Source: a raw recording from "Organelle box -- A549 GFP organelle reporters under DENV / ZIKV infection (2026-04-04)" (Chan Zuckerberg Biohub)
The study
Live human A549 lung adenocarcinoma cells, each well carrying one GFP-tagged organelle marker, were filmed in 3D on a spinning-disk confocal, either uninfected or infected with Dengue or Zika virus. Virus dose is not given.

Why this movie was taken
It is one of nine fields of the uninfected control well (D4) for the PEX3 line, for comparison with the Dengue (D5) and Zika (D6) wells; it was not chosen for what it shows. Left: GFP-PEX3, marking peroxisomes, as a maximum projection that may not span the cells' whole depth; gamma 0.7, fixed contrast, brightest parts can saturate. Right: label-free phase, one plane, reconstructed from brightfield. Virtual-stain channels are not shown. Five frames, at 0, 6, 12, 18 and 24 h after the first frame; in the infected wells filming began a few hours after virus was added. Scale 0.352 µm per pixel. Cells can move, divide or detach unseen between frames. Bleaching, drift and focus are uncorrected. Fields of one well may overlap and are not independent replicates.

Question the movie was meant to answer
Without virus, how do the amount and arrangement of the peroxisome signal, and the cells' shape and number, compare from frame to frame over 24 h?

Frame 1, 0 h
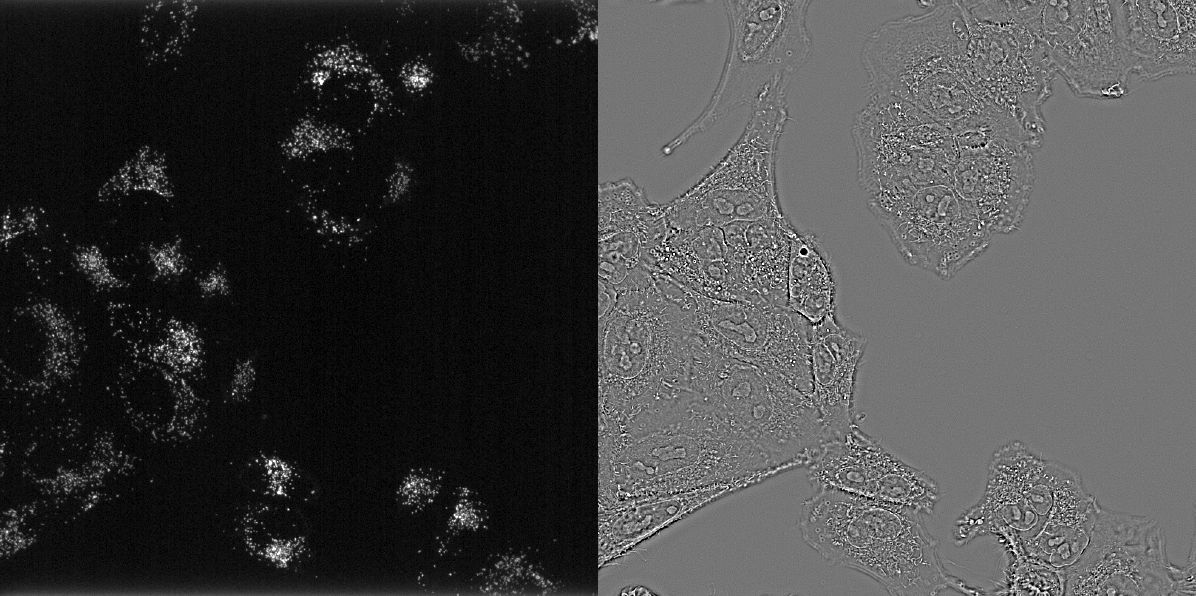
These A549 cells, an alveolar-type epithelial cancer line, are growing as flat, spread islands that cover about 60% of the field, with open substrate between them. The phase image shows intact nuclei with prominent nucleoli, cell-cell contacts and thin lamellae at the free edges. Several cells appear binucleate, so nuclei overestimate cells. One cell extends a long, thin process, which could be a retracting tail or an exploring protrusion. Nothing here looks like widespread rounding or death.

PEX3 sits in the peroxisomal membrane, where it docks PEX19 carrying newly made membrane proteins. Peroxisomes break down very-long-chain fatty acids and peroxide, help make ether lipids and, in other work, host MAVS antiviral signalling. They multiply by growth and fission, are removed by pexophagy, and move mainly along microtubules.

GFP-PEX3 marks many separate puncta, as expected for individual peroxisomes, with little diffuse signal. They leave the nuclei dark and mostly gather on one side of them, probably toward the microtubule-organizing centre, while others ring the nucleus or scatter outward. In one binucleate cell a single cluster lies between the two nuclei. Brightness and crowding differ between neighbours, which could reflect expression, peroxisome number or cell thickness.

Flavivirus capsids have been reported to bind PEX19 and to reduce peroxisomes, but a Zika capsid variant that no longer bound PEX19 still reduced them (PMC8874546), so the two may not be cause and effect. This uninfected well asks how much the population and its arrangement vary over 24 h without virus.

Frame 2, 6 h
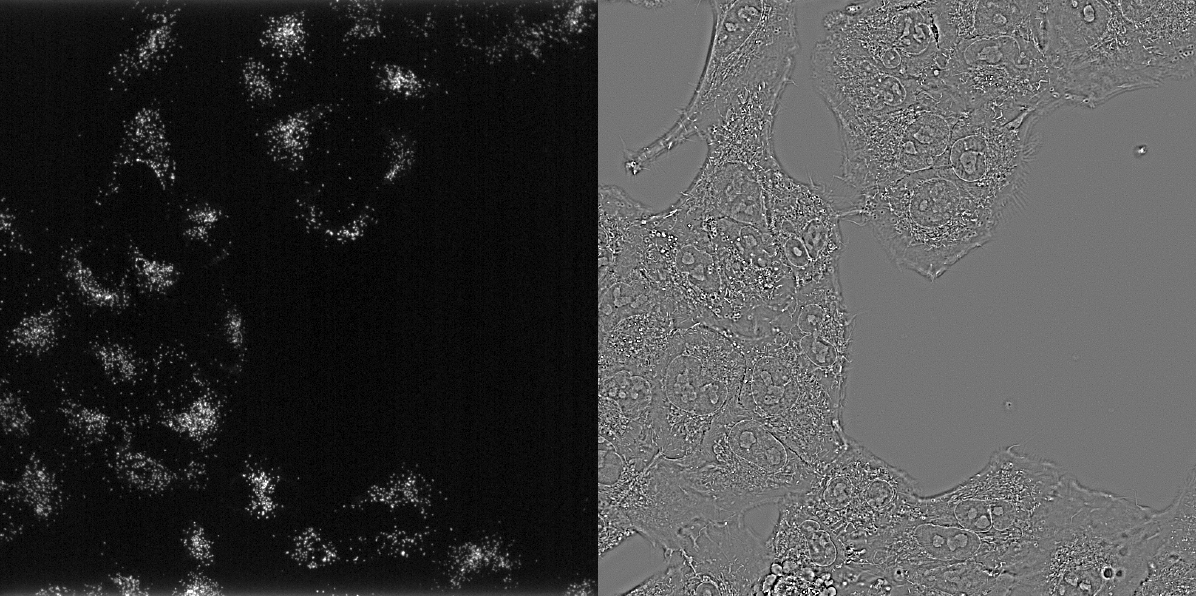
The uninfected cells are migrating and closing gaps: the left island now touches the upper one through a thin bridge, and the lower cells have joined into a nearly continuous sheet. Cell cover rises from about 60% to 67% of the field, mostly in the channel between islands and the spaces beneath and among the lower cells. The upper island's free edge on the clearing has barely advanced, and fine filaments along it are probably retraction fibres, left where the membrane pulled back. The left island appears to hold more nuclei, through division or arrival, neither of which was caught; because some cells are binucleate, more nuclei need not mean equally more cells. One blebbed, refractile body at the lower edge may be a dying cell, but its neighbours look healthy.

The peroxisomes stay punctate and juxtanuclear. Across the field, detected GFP-PEX3 puncta increase by roughly 15%, about as much as cell-covered area, so the density of peroxisomes in the sheet is nearly unchanged. In the left island some broad arcs and partial rings have given way to compact clusters, while other nuclei still carry crescents, probably as cells were rearranged or reshaped and their microtubule arrays reoriented. More clusters therefore need not mean more peroxisomes per cell.

The long process has broadened and its tip now lies about 13 µm further out, which fits a growing protrusion better than a retracting tail.

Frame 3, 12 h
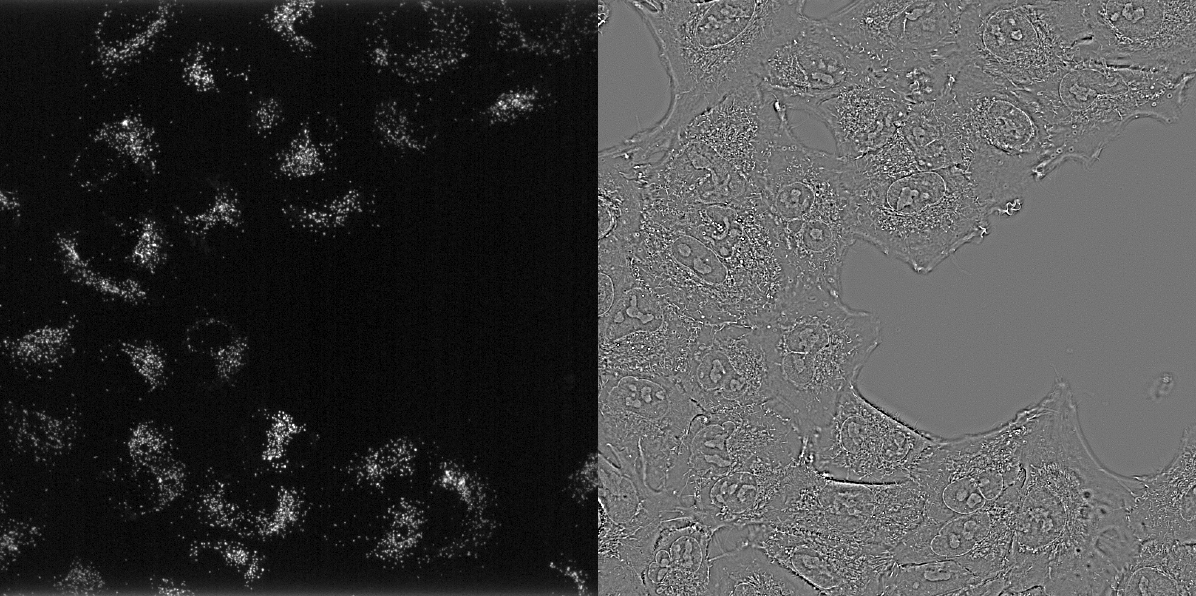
The uninfected cells keep closing the open substrate, now covering about 78% of the field. The thin bridge between the left and upper islands has become a broad junction around a small residual gap, and the lower sheet has pushed a pointed protrusion into the clearing. Its smooth, inward-curving margins suggest contractile actin cables pulling between adhesion points, though actin is not labelled. Most of the upper island's fine edge fibres are gone, leaving a smoother margin with small ruffled or blebbed patches. The long process is no longer separate, having probably merged into the spreading sheet. The refractile body at the lower edge has also gone; it may have detached, or been a rounded cell that re-spread.

GFP-PEX3 remains punctate, and detected puncta again increase about in step with the covered area. The share of scattered puncta hardly changes, so the population as a whole is not clustering. In one apparently binucleate cell at the left margin, a single file of separate puncta outlines one nucleus, while the main cluster lies on the side facing the clearing. This looks like peroxisomes lined up against the nucleus more than a continuous membrane. In the protruding cell an arc of peroxisomes also sits between the nucleus and the protrusion. Peroxisomes are probably being repositioned along microtubules as cells turn and pack together, although changes in focus or projection depth could also hide outlying ones.

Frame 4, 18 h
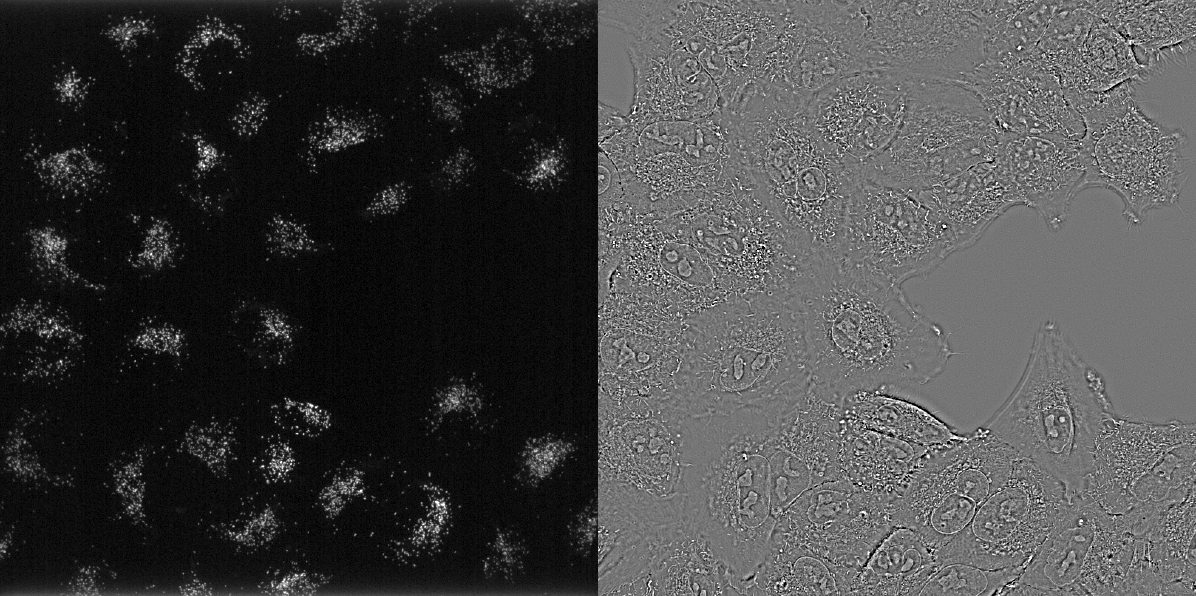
The uninfected cells continue to spread as a sheet, now covering about 88% of the field. The small residual gap between the left and upper islands has sealed, and the upper margin now advances into the clearing by short lobes separated by concave edges. The lower sheet's pointed protrusion now holds a whole cell, nucleus included. If I have followed it correctly, its nucleus moved nearly 30 µm and its tip about 20 µm, so the cell body has followed its leading lamella forward. A broad lamella also extends from the left margin.

Peroxisomes travel with these cells. In the pointed cell, GFP-PEX3 puncta gather on the nuclear side facing the tip, as they did before the nucleus moved. The cell whose nucleus was outlined by puncta, if I have followed it correctly, has moved toward the clearing with its main cluster still on that side, and the outline is now mostly lost. This fits a microtubule-organizing centre in front of the nucleus, though neither centrosomes nor microtubules are labelled. Elsewhere, a long arc has apparently shortened into a compact cluster with a trailing tail.

GFP-PEX3 stays punctate. Detected puncta rise by only about 8%, slightly less than the covered area, and the number of distinct clusters has not clearly changed, so this interval is mainly spreading and rearrangement. No division was caught.

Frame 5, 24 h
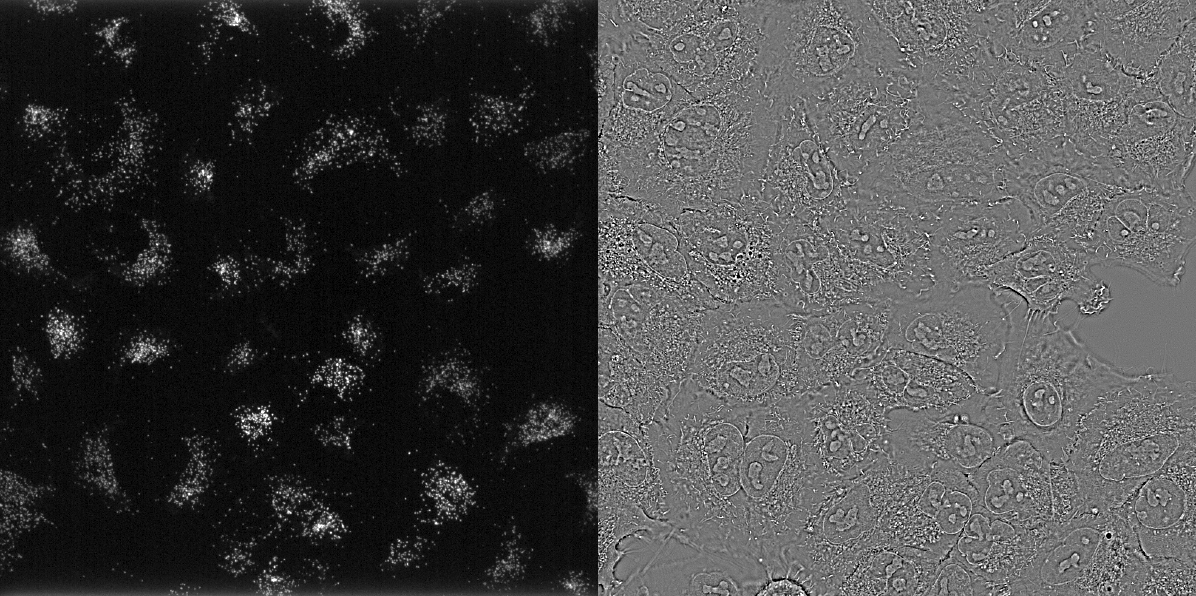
The uninfected cells have nearly closed the clearing and now cover about 98% of the field. The lower sheet's pointed cell has reached the upper sheet with a broad lamella, the left-margin cell has spread up to it, and open substrate remains only toward the right margin. Cells occupy the former gap through migration and possibly unseen divisions. One rounded cell at the lower edge, with radiating fibres and few puncta in view, could be entering mitosis or detaching. A blebbed body at the gap's rim holds no visible GFP-PEX3 puncta, so it is more likely a retracting process or debris than a whole cell.

Peroxisomes have entered the gap with the cells, adding GFP-PEX3 clusters there. The formerly pointed cell keeps an arc on the nuclear side facing the upper sheet. Its puncta are a little dimmer and more spread out, but the signal in that arc is about the same in total, so flattening is a better explanation than loss. One upper cluster has broadened into a wide arc, while a lower crescent apparently became rounder, so spreading and gathering both occur without virus.

Across 24 h, covered area and detected puncta both rise about 1.7-fold, leaving puncta per covered area unchanged. Summed signal rises only about 1.3-fold, so signal per covered area falls by roughly a fifth; thinner cells, bleaching or focus could explain this. Position and crowding vary considerably, so infected wells need per-cell comparisons.

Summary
The uninfected A549 cells behave as a migrating epithelial sheet that carries its peroxisomes along with each cell. At 0 h, separate islands surround open substrate. By 6 h a thin bridge joins the left and upper islands, by 12 h it is a broad junction, and by 18 h the residual gap has sealed. The lower sheet sends out a protrusion at 12 h; a nucleated cell occupies it at 18 h and reaches the upper sheet by 24 h, when little substrate remains open. The gain is steady, roughly 4,200 to 4,800 µm² of newly covered substrate in each 6 h. Migration, spreading, and probably unseen divisions, fill the space.

PEX3 helps insert peroxisomal membrane proteins, so its puncta report peroxisomes and not their metabolic activity. They stay punctate throughout, mostly gathered beside or around nuclei. Their arcs, crescents and compact clusters change as cells move and spread, probably through microtubule-based transport and changes in cell shape. Only occasional rounded or blebbed bodies hint at mitosis, detachment or death.

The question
The movie answers partly. Without virus, cells go from islands covering about 59% of the field to a near-continuous sheet covering about 98%, through about 67, 78 and 88%. Nuclei counted by eye rise from the low thirties to the low fifties, but some cells are binucleate, so cell number is less certain.

Detected GFP-PEX3 puncta rise about 1.7-fold, matching the covered area, so puncta per covered area end where they began. Summed signal rises only about 1.3-fold, so signal per covered area falls by about 22%. Three other fields of this well changed by less than 10% either way, so the fall is not general to the well, and thinner cells, bleaching or focus could cause it. The share of scattered puncta stays at 14 to 17%, so there is no clear trend toward clustering or dispersal, although individual cells change.

The amount per cell is not settled: cells were neither segmented nor tracked, crowded puncta merge, the projection may miss depth, and bleaching is uncorrected. One field also cannot represent the well or show a viral effect.

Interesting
1. At 12 h, separate GFP-PEX3 puncta line up around one nucleus of an apparently binucleate cell, with a partial arc at 6 h and little left at 18 h. Aligned peroxisomes fit best; some PEX3 in the nuclear envelope or ER remains possible, since PEX3 can reach peroxisomes through the ER (PMC4172262). Confidence is moderate for the puncta, low for the cause. Co-imaging an ER marker with catalase or PMP70 at higher resolution would separate these.

2. Two cells entering the gap keep peroxisomes on the nuclear side facing their advance: the pointed cell from 12 to 24 h, and the left-margin cell, if followed correctly, from 6 to 24 h. This may reflect a forward-placed centrosome, or simply more cytoplasm ahead of the nucleus. Confidence is moderate for the position, low for the cause. Frequent tracking with centrosome and microtubule labels, plus brief nocodazole treatment, would test it.

3. Free margins repeatedly form smooth concave arcs between protrusions, especially at 12 and 18 h, while lamellae also advance. In other epithelia, convex edges favour crawling and concave edges purse-string contraction (PMC12527913), so closure here may combine both. Confidence is high for the shapes, low for the cables. Live actin and myosin labelling, edge laser cuts, and myosin or Arp2/3 inhibition would test this.

